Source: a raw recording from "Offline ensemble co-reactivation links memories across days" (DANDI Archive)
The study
The authors image dorsal CA1 neurons in freely moving mice, with EEG/EMG, as mice explore a neutral chamber, receive weak or strong foot shocks in another chamber two days later, rest in the home cage and take memory tests. It asks whether reactivation of neuron groups after learning links memories formed on different days.

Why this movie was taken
It is one recording of many, not chosen for what it shows. An adult male wild-type mouse is back in the shock chamber one day after weak (0.25 mA) shocks; none are given here. Neurons express GCaMP6f (AAV1-Syn), brighter when calcium rises. One-photon Miniscope through an implanted lens. Left: fluorescence, vessels dark. Right: dF/F against each pixel's 25th percentile in this clip, black -3.9% to white +37.1%; brain movement can also outline vessels. Clip 0 to 57.75 s of a 5 min session, 173 frames, each averaging 10 raw frames (about 0.33 s), pixels binned 2x2, no motion or bleaching correction; scale not recorded. Freezing was scored in ten bouts of 0.5 to 1.5 s (first 7.2 s, longest 12.9 to 14.4 s, last 55.4 s); body movement scored highest around 23 to 25 and 50 to 52 s.

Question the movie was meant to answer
Which CA1 neurons change fluorescence during the test, when and where, and does this vary with freezing or movement?

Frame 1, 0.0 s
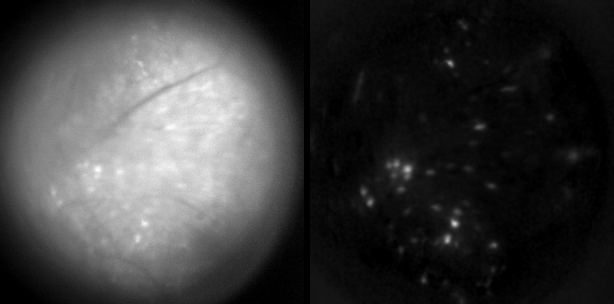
Dorsal CA1 is a thin sheet of tightly packed pyramidal cells, with scattered interneurons that the synapsin promoter can also label. When a cell fires, especially in a burst, calcium enters through voltage-gated channels and GCaMP6f brightens within a fraction of a second, then fades over roughly a second as calcium is cleared, so each signal trails the spikes behind it. In other work, most CA1 pyramidal cells are silent at any moment, and particular subsets fire according to place, movement and context. Here the mouse is back where it was weakly shocked a day earlier, and the test is which cells become active and whether that follows freezing or movement.

At the outset CA1 is already sparsely active: a few dozen soma-sized spots stand above their own low baselines while most of the labelled tissue stays near zero. The strongest are a tight group of about five neighbours well below the long vessel, a pair beside them, and two cells deeper in the same part of the field, with a small separate group across the vessel. Probably these cells have just fired, but one frame cannot separate rising from decaying calcium. The diffuse glow is probably out-of-focus neuropil and deeper cells. No freezing is scored yet, so this activity precedes the first bout.

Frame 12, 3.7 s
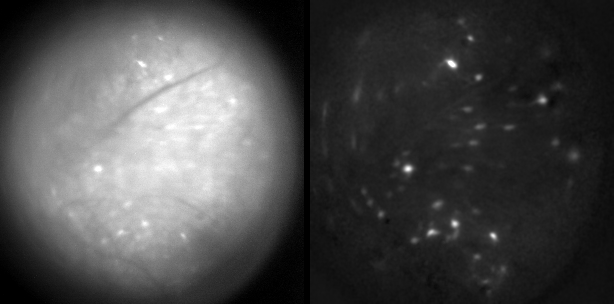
CA1 activity passes from one small set of cells to another over these 3.7 s, with no freezing scored. The tight group of neighbours does not act as a unit. One cell climbs within 0.7 s, stays very bright past 2 s and is only partly dimmed now, while its closest partner peaks near 0.7 s and fades. That plateau outlasts a single GCaMP6f transient, so the cell probably kept firing in repeated bursts. Of the two deeper cells, one dims by 1.3 s and then recovers, suggesting renewed firing, while the other fades away.

Meanwhile new cells join: one on the far side of the field by 2.0 s, another beyond the deep pair at about the same time, and the cell across the vessel, which rises sharply from 2.4 to 3.0 s. Active cells are scattered among quiet ones, as expected if neighbours in CA1 carry different inputs, perhaps following the mouse's changing position. The brief field-wide dip at 2.4 s is too uniform to be cell-specific silencing.

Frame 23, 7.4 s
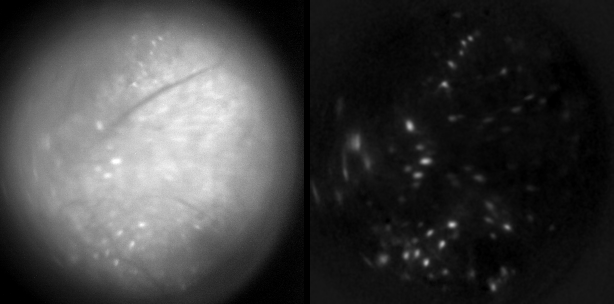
CA1 keeps handing activity between cell groups, now with brief local co-activation. At the lower margin a few neighbours light up together inside a blurred halo by 4.0 s, peak at 4.4 s and lose about half their signal by 5.0 s, as expected after a short burst of firing. By 5.0 s several cells join the bright neuron below the near end of the vessel. Two of them strengthen until about 6.0 s as that neuron fades, so these neighbours overlap but do not share one time course. A diffuse patch in the lower field peaks near 5.7 s and largely fades by 6.7 s, probably out-of-focus somata or neuropil sharing input.

The frame at 7.4 s falls just after the first freezing onset, at 7.2 s. Several lower cells have newly brightened, and so has one beside the near end of the vessel, but that one was already rising at 6.7 s. Turnover therefore began before the mouse was scored as freezing, and one bout cannot link these cells to it. Cells across the vessel, recruited by 5.0 s, dim gradually.

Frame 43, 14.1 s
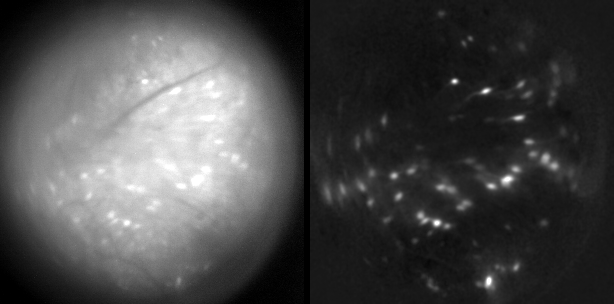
CA1 recruits its broadest set of cells so far during the longest freezing bout (12.9 to 14.4 s). A compact group of about five neighbours in the middle of the field is barely above baseline at 12.8 s and lit at 13.1 s, with another small group below. By 13.8 s one of the five has become very bright, and many more somata form a broken band across the field. The vessel stays in place, so brain movement does not readily explain these spots.

Before this, the set active at 7.4 s mostly fades by 10.7 s. Two lower-field cells brighten by 8.4 s. Neighbours at the lower margin flare from 9.1 s and peak at 9.4 s, inside a second freezing bout (9.2 to 10.0 s). An adjacent group there peaks at 11.4 s, with no freezing scored, and decays by 13.1 s.

Some cells beyond the vessel were already active at 11.8 s, so not all of the later set is tied to freezing, but the middle group and most of the band switch on within it. In other work, sharp-wave ripples co-occur with synchronous CA1 calcium events in immobile mice and can be spatially local or widespread (PMC9640218), which could contribute here. The cells build up over more than a second, though, and position or the preceding movement could also explain them. The first bout showed no comparable surge.

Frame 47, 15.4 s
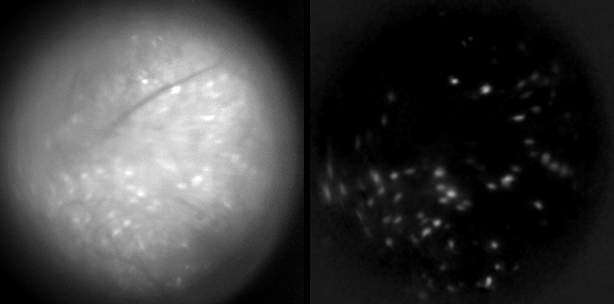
CA1 replaces its recruited set as freezing ends at 14.4 s. The large band fades gradually: the brightest of the five middle neighbours and the strong cell at the lower margin dim over about a second, as expected when firing slows and calcium is cleared. From 14.8 s an isolated cell appears in the quiet area beyond that group. By 15.1 s one neighbour of the mid-field pair has brightened, followed by a cell beside it, while many others light up in the lower field near the active band. These onsets follow freezing, so they fit resumed movement or a changed position better than immobility, though one offset proves neither.

An elongated neuron near the vessel shows a thin lateral process that fades by 15.1 s. CA1 pyramidal dendrites run mostly across the sheet, so this may be an interneuron, but vessel-edge motion could contribute.

The field-wide fall at 15.1 to 15.4 s exaggerates dimming, and a small focus shift could change which cells are seen.

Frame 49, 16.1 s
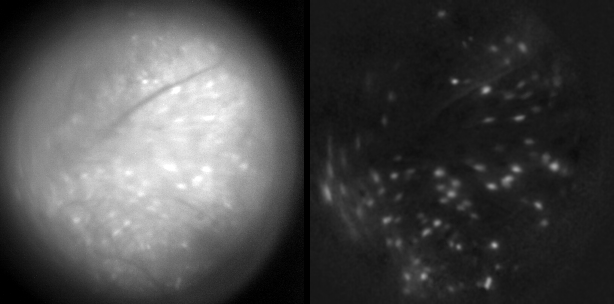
CA1 keeps turning over cell by cell more than a second after the longest freezing bout ended. In the chain of neighbours on the far side of the field, the second cell brightens while the first and third fade, so adjacent neurons are again on different time courses. Next to an elongated neuron below the vessel, a similar one appears at 15.8 s and strengthens by 16.1 s. A cell by the bright mid-field pair also climbs, and several somata appear across the vessel. At the lower margin, a cluster flares mostly within the last third of a second, suggesting near-synchronous firing.

Meanwhile the two strong cells flanking the vessel stay bright, probably through repeated spiking. These onsets could reflect changing position or movement; their delay makes them hard to assign to the end of freezing itself.

The field-wide signal rebounds and the vessel edge is outlined, so slight motion or focus change may inflate the faintest new cells, but it cannot explain neighbours changing in opposite directions.

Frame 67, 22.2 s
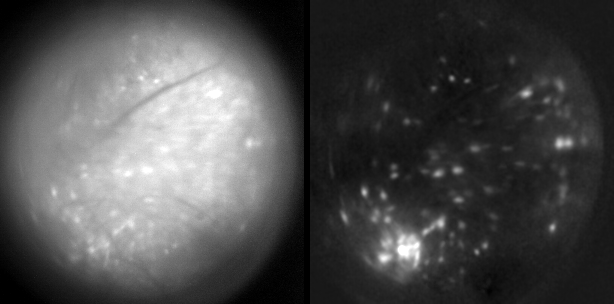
CA1 produces two large local co-activations in this interval, one outside freezing and one that runs into it. Cells on the side of the field below the vessel's near end light up within a weak halo by 17.1 s. One of them stays near its maximum from 17.5 to 18.8 s and then declines, while two neighbours strengthen until 19.5 to 20.1 s and outlast it. At 18.5 s a second group beside them, deeper in the field, switches on within a third of a second. With its halo, this makes the widest active area so far, and no freezing is scored. Across the vessel, the brighter cell of a pair peaks at 17.5 s and gives way to its partner by 19.8 s, so turnover there remains cell by cell.

From 21.1 s a few cells near the lower margin brighten. By 22.2 s many neighbours are lit inside a dense halo, clearly in raw fluorescence too, while the vessel stays put. The halo probably mixes neuropil and out-of-focus cells, so the somata cannot be counted. This burst starts before a short freezing bout (22.1 to 22.6 s) and rises most steeply at its onset, so a ripple-like shared input during immobility is possible, as is shared input tied to position. Abnormal calcium waves are another possibility at a margin that flares repeatedly. They have been described in CA1 with other viral GCaMP6 variants, but those crawl at 5 to 25 µm/s with plateau-like activity (PMC11265795), slower than this onset.

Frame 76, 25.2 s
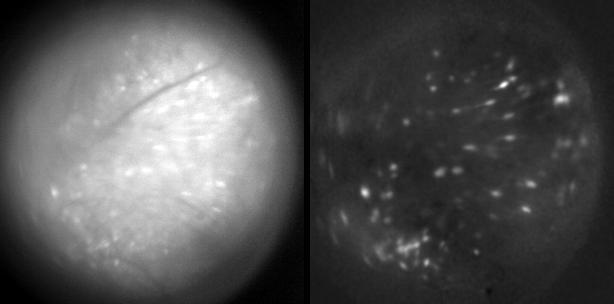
CA1 brings its most intense local burst to a peak during a short freezing bout (22.1 to 22.6 s), then lets it subside and shifts activity toward cells across the field during the movement peak (23 to 25 s). The lower-margin cluster is strongest at 22.5 s, stays intense until 22.8 s, then falls steeply to 24.2 s, leaving a few individually lit cells as its halo collapses. The streak fades too. A small group beside the cluster joins at 22.5 s, but no front moves on through the tissue. This favours a shared burst followed by calcium clearance over a slowly spreading abnormal wave, though repeated local hyperexcitability remains possible.

Meanwhile an elongated neuron beside the vessel rises from 23.2 s and is very bright by 24.2 s, as the rounder cell next to it fades. Far-side cells follow: one brightens from 23.8 s and strengthens, while the older pair there dims. Two lower cells appear in turn at 24.2 and 24.8 s. This stagger suggests recruitment along the mouse's path rather than one movement-locked volley.

By 25.2 s a thin process links two somata below the vessel, perhaps a lateral neurite. The diffuse late rise may be a focus or illumination change.

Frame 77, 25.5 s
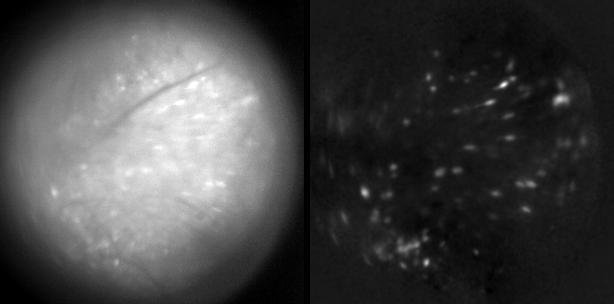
CA1 adds a few cells one at a time just after the movement peak, while most of the active set carries over. On the far side of the field, a barely visible cell brightens within a third of a second beside a neighbour that was already lit, making a clear pair in raw fluorescence too. A rise this fast fits a short burst of spikes, with the two neighbours starting at different times. A fainter cell appears below the mid-field pair, and one across the vessel strengthens. At the lower margin one soma stays bright as the remains of the cluster dim, so it probably kept firing after the shared burst.

The diffuse rise at 25.2 s has already reversed across the whole field, which supports a focus or illumination change and means the general dimming is not silencing. The cells that brighten do so against this fall, so their activation is more convincing. One new pairing cannot be tied to movement ending.

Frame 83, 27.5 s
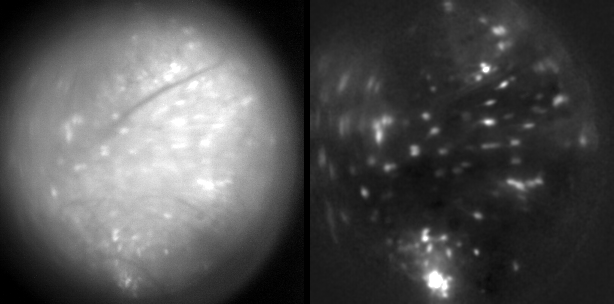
CA1 replaces much of its active set within about a second, recruiting cells across the whole field once the movement peak has passed. A cell on the near side of the field appears at 25.9 s and builds for over 1.5 s as neighbours join it. From 26.5 to 27.2 s somata light up through the middle, below the vessel and across it, while the mid-field pair and the bright cell beyond the vessel's far end fade. The vessel holds its place, so opposite changes argue for a real handover. The far-side pair becomes a jagged chain, probably as adjacent cells or neurites join.

At the lower margin, a new flare is absent at 26.5 s, clear by 26.9 s and saturated by 27.2 s. Its core lies closer to the edge than the fading earlier cluster, so a different local group probably fires together. A soma between them rose by 26.2 s, before the halo, so local recruitment was staggered. Repeated flares here keep hyperexcitability possible, but simultaneous distant onsets do not look like a spreading wave. Movement is low but no freezing is scored, so a surge this large does not require a freezing bout; changed position or behaviour could drive the wider turnover.

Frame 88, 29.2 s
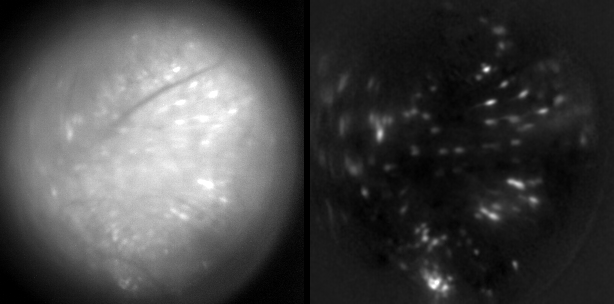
CA1 lets the lower-margin burst subside and, about a second later, recruits a separate group between that margin and the far-side chain. The margin flare stays saturated until 27.9 s, then its halo collapses by 28.5 s and individual somata emerge, as expected when a brief shared burst ends and calcium is cleared. The new group is barely detectable at 28.5 s, clear beside a fading cell at 28.9 s, and several cells strong by 29.2 s, also in raw fluorescence. Quiet tissue separates it from the margin, so this looks like new local recruitment, not spread.

Below the vessel, several neighbours also climb from 28.9 s, while the far-side chain keeps one cell bright as its partners fade. Shared input at a new position could explain these near-simultaneous onsets; no listed freezing or movement time matches them.

Many spots on this side share one stretched orientation, probably from lens aberration, so elongation noted earlier is weak evidence for interneurons.

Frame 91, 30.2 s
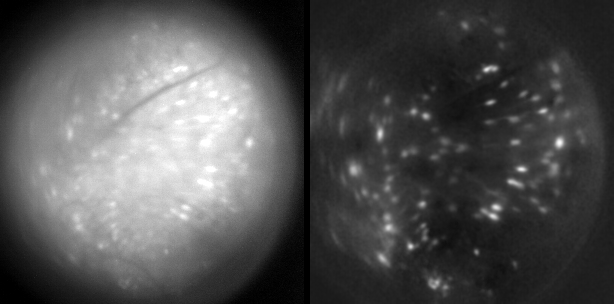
CA1 widens recruitment across much of the field during a short freezing bout (29.8 to 30.3 s). The main surge is below the vessel's near end, on the opposite side from the group that appeared a second earlier. There a cell at the fringe of the lower-margin cluster rises by 29.5 s, two farther out are clear by 29.9 s, and by 30.2 s a broken row of somata and a diffuse haze have joined them in tissue that was dark. A blurred soma higher on that side strengthens throughout.

Below the vessel's far end, one cell goes from faint at 29.5 s to very bright by 30.2 s, and a neighbour of the far-side chain lights up by 29.9 s. A second cell joins one across the vessel. The group recruited at 29.2 s stays lit, and the lower-margin cells keep fading.

The outward order near the margin gives some support to local spread. But near-simultaneous onsets on both sides, with quiet cells left between, fit shared input to a scattered ensemble better than a slow wave. Most of the rise comes after freezing begins, so a ripple-like event during immobility could contribute, although the first cells precede it.

Diffuse signal rises while the vessel holds its place, so a focus or illumination change may inflate the faintest cells but not these strong onsets, visible in raw fluorescence too.

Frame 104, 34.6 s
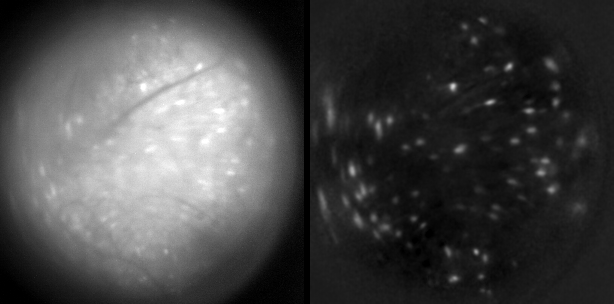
CA1 reaches its widest spread of separately lit cells just after the short freezing bout ends, at 30.5 s, then lets the set thin out. Activity concentrates beside the lower margin, below the vessel's near end. One soma there climbs from 30.2 s, peaks near 31.9 s beside a strong neighbour and stays intense until about 32.6 s, as expected if a cell keeps bursting for two seconds. Its halo weakens from about 32.2 s and the soma is dimmer by 33.2 s, while cells around it stay lit or come on later. The intense core stays put and its surroundings clear, which weakens the case for local spread.

Elsewhere, a cell below the vessel's far end peaks at 31.6 s, another appears mid-field by 32.2 s and outlasts it, and the chain by the vessel's near end gains partners by 33.2 s. The mid-field pair fades. A small lower-margin flare around 33.2 s subsides by 34.6 s, when two cells across the vessel are bright in raw fluorescence too.

A second, longer freezing bout (32.6 to 33.5 s) brings only this small flare and a few partners while the population declines, so freezing alone does not set off a large surge.

Outlined vessel edges and newly visible curved lines suggest a focus shift that may exaggerate the general dimming.

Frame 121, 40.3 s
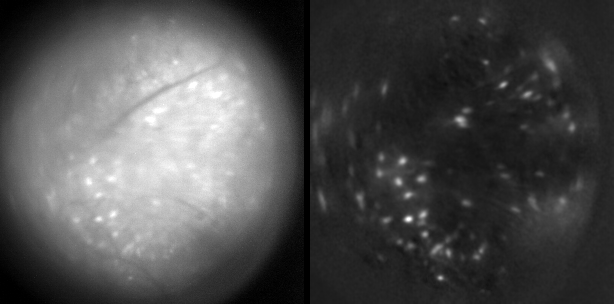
CA1 produces two local recruitments, each overlapping a short freezing bout. Somata along the lower margin light up within a weak haze by 36.6 s, just before freezing is scored (36.8 to 37.5 s). The band is strongest from 36.9 to 37.3 s and dims by 38.3 s, as expected for overlapping bursts and calcium clearance. One soma at the band's inner edge joins at 36.6 s, fades by 38.3 s, then surges by 39.3 s as most partners decline, probably through renewed firing.

From 39.9 to 40.3 s, during the next bout (39.7 to 40.5 s), about six to eight neighbours fill the quiet tissue inward of the band, also clear in raw fluorescence. This inward order keeps local spread possible, but the new cells appear as discrete somata within half a second while the margin dims, which fits a new ensemble at least as well. Ripple-related input during immobility could drive both events; the first began slightly early, so a pause or changed position before scored freezing is also possible.

The chain by the vessel's near end fades early. Below the vessel, a cell strongest near 36.6 s gives way to its neighbour by 40.3 s. The haze near the opposite lower margin is probably out-of-focus neuropil or a focus change.

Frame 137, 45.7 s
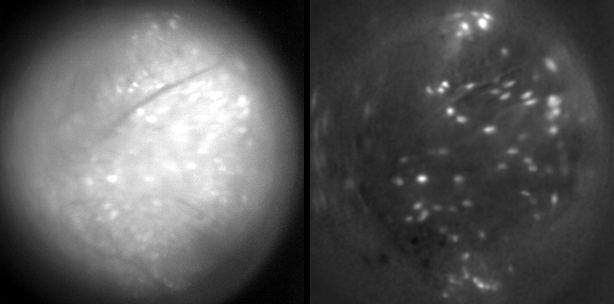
CA1 shifts its active set across the sheet, from the group inward of the lower margin to cells around and beyond the vessel, as the mouse starts moving more. In that inward group one soma saturates by 41.3 s and stays strong through 42.0 s as the margin cells fade, then most of the group dims by 44.0 s. One member surges again from 45.3 to 45.7 s while its partners stay weak, probably through renewed firing.

Cells below the vessel strengthen from 43.0 s. A soma across it goes from undetectable at 43.0 s to very bright at 44.0 s, then fades as two neighbours light up by 45.7 s, also in raw fluorescence. A cluster beyond the vessel grows from one strong cell to several. These distant recruitments begin while body movement is high (about 42.3 to 44.3 s), so they fit locomotion or a new position, and they weaken the local-spread reading of the inward group.

The lower margin flares again, from small spots at 43.3 s to a haloed group at 44.7 s that resolves into a row of somata by 45.7 s. Recurrent hyperexcitability there remains possible. The late diffuse rise and outlined vessel suggest a focus shift or slight brain motion that may inflate faint cells.

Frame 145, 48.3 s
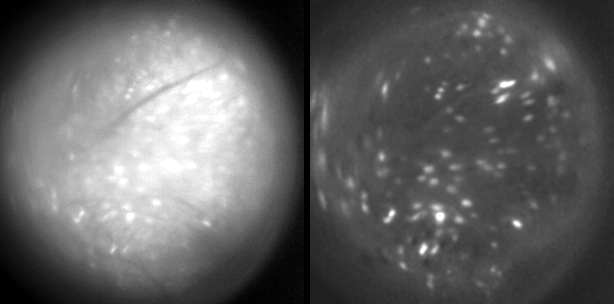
CA1 replaces most of its active set within about a second, now centred on the lower field on the side away from the vessel. A soma at its outer edge appears by 46.0 s as a few lower-field cells strengthen. By 46.7 s a neighbouring cell and two side-by-side somata farther down are bright, also in raw fluorescence. The cell that surged at 45.7 s dims while a neighbour rises and overtakes it by 47.3 s, so spiking again passes between adjacent cells. One lower soma builds from faint to saturated by 48.0 s and stays there, probably through repeated bursts.

Meanwhile the lower-margin row and the clusters beyond the vessel fade, but one cell below the vessel becomes intense by 46.7 s and persists. Scattered onsets without a dense halo fit a new ensemble, perhaps at a new position, better than local hyperexcitability. Body movement is already high through this handover (about 46 to 48 s) and no freezing is scored, so movement through the chamber is a plausible driver. The diffuse rise at 48.3 s is probably a focus or illumination change.

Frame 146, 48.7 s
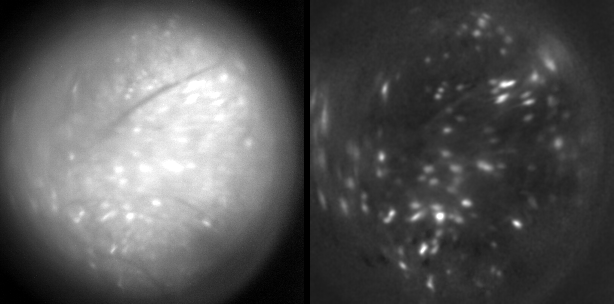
CA1 adds a few cells to an ensemble that otherwise carries over. Below the middle of the vessel, a soma goes from barely detectable to clear within a third of a second, while the two cells deeper in the field brighten into a single elongated signal, probably because their blurred somata overlap. A neighbour also appears beside the intense cell near the vessel's far end, and an isolated cell brightens farther toward that edge of the tissue. Onsets this fast fit short bursts of spikes in separate cells.

The saturated lower soma and the intense pair below the vessel persist, so they probably kept firing. One of the two side-by-side lower cells weakens while its partner stays bright.

The diffuse rise at 48.3 s has reversed across the field, supporting a focus or illumination change, so the general dimming is not silencing. The new onsets stand out against that fall and precede the 50 to 52 s movement peak, but this short step cannot link them to it.

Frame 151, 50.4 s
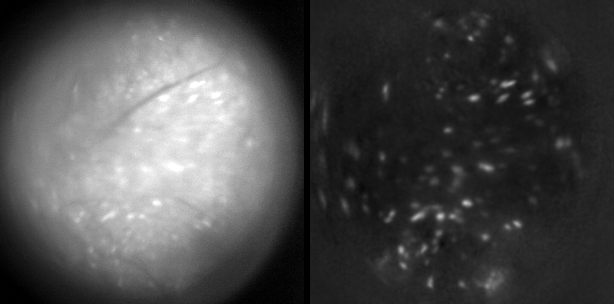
CA1 lets its lower-field ensemble wind down while cells elsewhere switch on as the second movement peak (50 to 52 s) begins. The saturated lower soma dims steadily from 49.0 s, and the side-by-side pair below it also fades. This slow decline fits falling spike rates and calcium clearance. The elongated neighbour of the saturated soma instead strengthens until about 49.7 s, and another beside it emerges by 49.4 s, so firing again passes between adjacent cells. A thin arch over them could be a neurite or blurred somata.

Below the middle of the vessel, a soma becomes clear by 50.0 s and bright by 50.4 s, also in raw fluorescence. A lower-margin cluster builds within a haze from about 49.4 s, whereas a separate group and a new partner for the isolated far-side cell appear mainly at 50.4 s.

Some recruitment thus precedes the movement peak and some coincides with its start, fitting preparation, position or shared input as well as movement itself. The quiet gap between the two margin groups argues against a single spreading wave, though local hyperexcitability remains possible.

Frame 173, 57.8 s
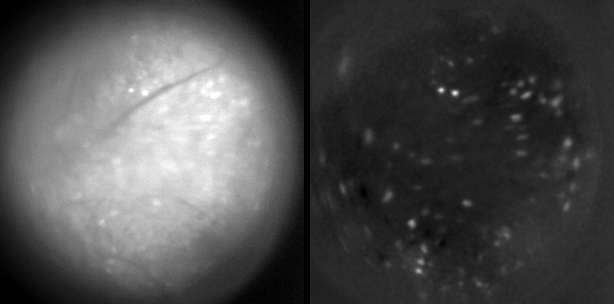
CA1 hands activity from lower-field and margin cells to a sparser set around the vessel as movement gives way to the last freezing bout (55.4 to 55.9 s). At the lower margin two somata saturate by 51.7 s and fade gradually, while a lower-field row fills in by 52.7 s, at the end of a short bout (52.1 to 52.7 s), and weakens by 54.1 s. Below the vessel, a soma bright from 51.7 to 54.1 s trails a thin curved line, either a neurite or a small vessel edge.

One cell across the vessel, one in the lower field and one on the far side are rising by 55.1 s and very bright by 55.4 s, so their firing began before freezing was scored. At 55.7 s, inside the bout, a column of somata below the vessel's far end and a group deeper in the lower field switch on together. The across-vessel cell stays bright as its neighbour climbs to match it by 57.1 s; the lower one dims.

One lower-field soma that was bright at 50 s fades until 55.4 s and rebrightens by 56.1 s, so a cell can drop out and rejoin. Across the clip, several of the sharpest surges fall in or beside freezing bouts, but some bouts have none and some large surges occur without freezing. Position remains untested.

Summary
Dorsal CA1 represents experience through sparse, changing sets of firing cells; GCaMP6f reports each burst with a fast rise and a decay of about a second. Here, active somata stayed scattered among quiet ones, and the set kept changing. About two dozen cells stood out at 0 s. Recruitment broadened across the field at 13.1 to 14.1 s, then changed by 16.1 s as adjacent neurons brightened and dimmed in opposite directions. Local groups flared together repeatedly near the lower margin and beside it, most strongly at 18.5 s, 22.2 to 22.8 s, 26.9 to 27.9 s and 36.9 to 37.3 s. The largest number of separate cells was lit at 30.5 s, on both sides of the field. Activity later moved inward from the margin (40.3 s), toward the vessel (44.0 to 45.7 s), and to the lower field (46.7 to 48.0 s). By 57.8 s a sparser set included two bright neighbours across the vessel. Some cells held plateaus of a second or more, probably through repeated bursts. Shared input, from changing position or from ripple-like events during pauses, probably drives the turnover, but neither was recorded here.

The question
The movie answers this partly. It shows clearly which cells change, where and when: scattered somata across the field turn over within about a second, with denser local flares (compare 0.0, 16.1, 27.5, 45.7 and 57.8 s). It also suggests a partial link to freezing. New brightening averaged about twice as high during scored freezing as outside it, and five of the seven steepest surges (13.4, 22.2, 30.5, 36.9 and 55.7 s) peaked in or within 0.3 s of a bout. Several began just before scoring, though; two large surges (18.5 and 27.2 s) had no freezing, and bouts at 7.2 and 32.6 s brought little. Total active area did not clearly differ, and activity showed no clear overall relation to movement, although handovers at 43 to 48 s fell in a restless period. With ten short bouts chosen after the fact and no position track, the link is tentative. It is not evidence of memory: the same mouse showed a similar excess around four bouts in a neutral chamber before any shock, and no average excess in a novel chamber after conditioning. Memory-related reactivation cannot be judged without matching cells across sessions.

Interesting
1. Brief surges of co-activation cluster around short freezing bouts. In other work, sharp-wave ripples, local or widespread, accompany synchronous CA1 calcium events in immobile mice (PMC9640218), so ripples are a plausible cause; the pause itself or a favoured stopping place could also explain it. Confidence is moderate for the timing and low for the cause. Test with simultaneous hippocampal field recordings and the full session.

2. Lower-margin cells flare together repeatedly, often within a halo. They could share input, or viral GCaMP expression could have made this tissue hyperexcitable. Recurrence is clear; cause is uncertain. The flares rose and began to fall within about a second, whereas the reported abnormal waves crawl at 5 to 25 µm/s with plateau-like activity (PMC11265795). Haloed flares also occurred in this mouse before any shock, so they are not specific to the memory test. Test with a lower viral dose and histology.

3. Adjacent neurons often replace one another, as at 16.1 and 46.7 to 47.3 s. Neighbours may carry different place fields, or inhibition may help separate their firing. Opposite changes are convincing; mechanism is a guess. Motion-correct and extract cells, compare them with tracked position and shuffled data, then silence interneurons.

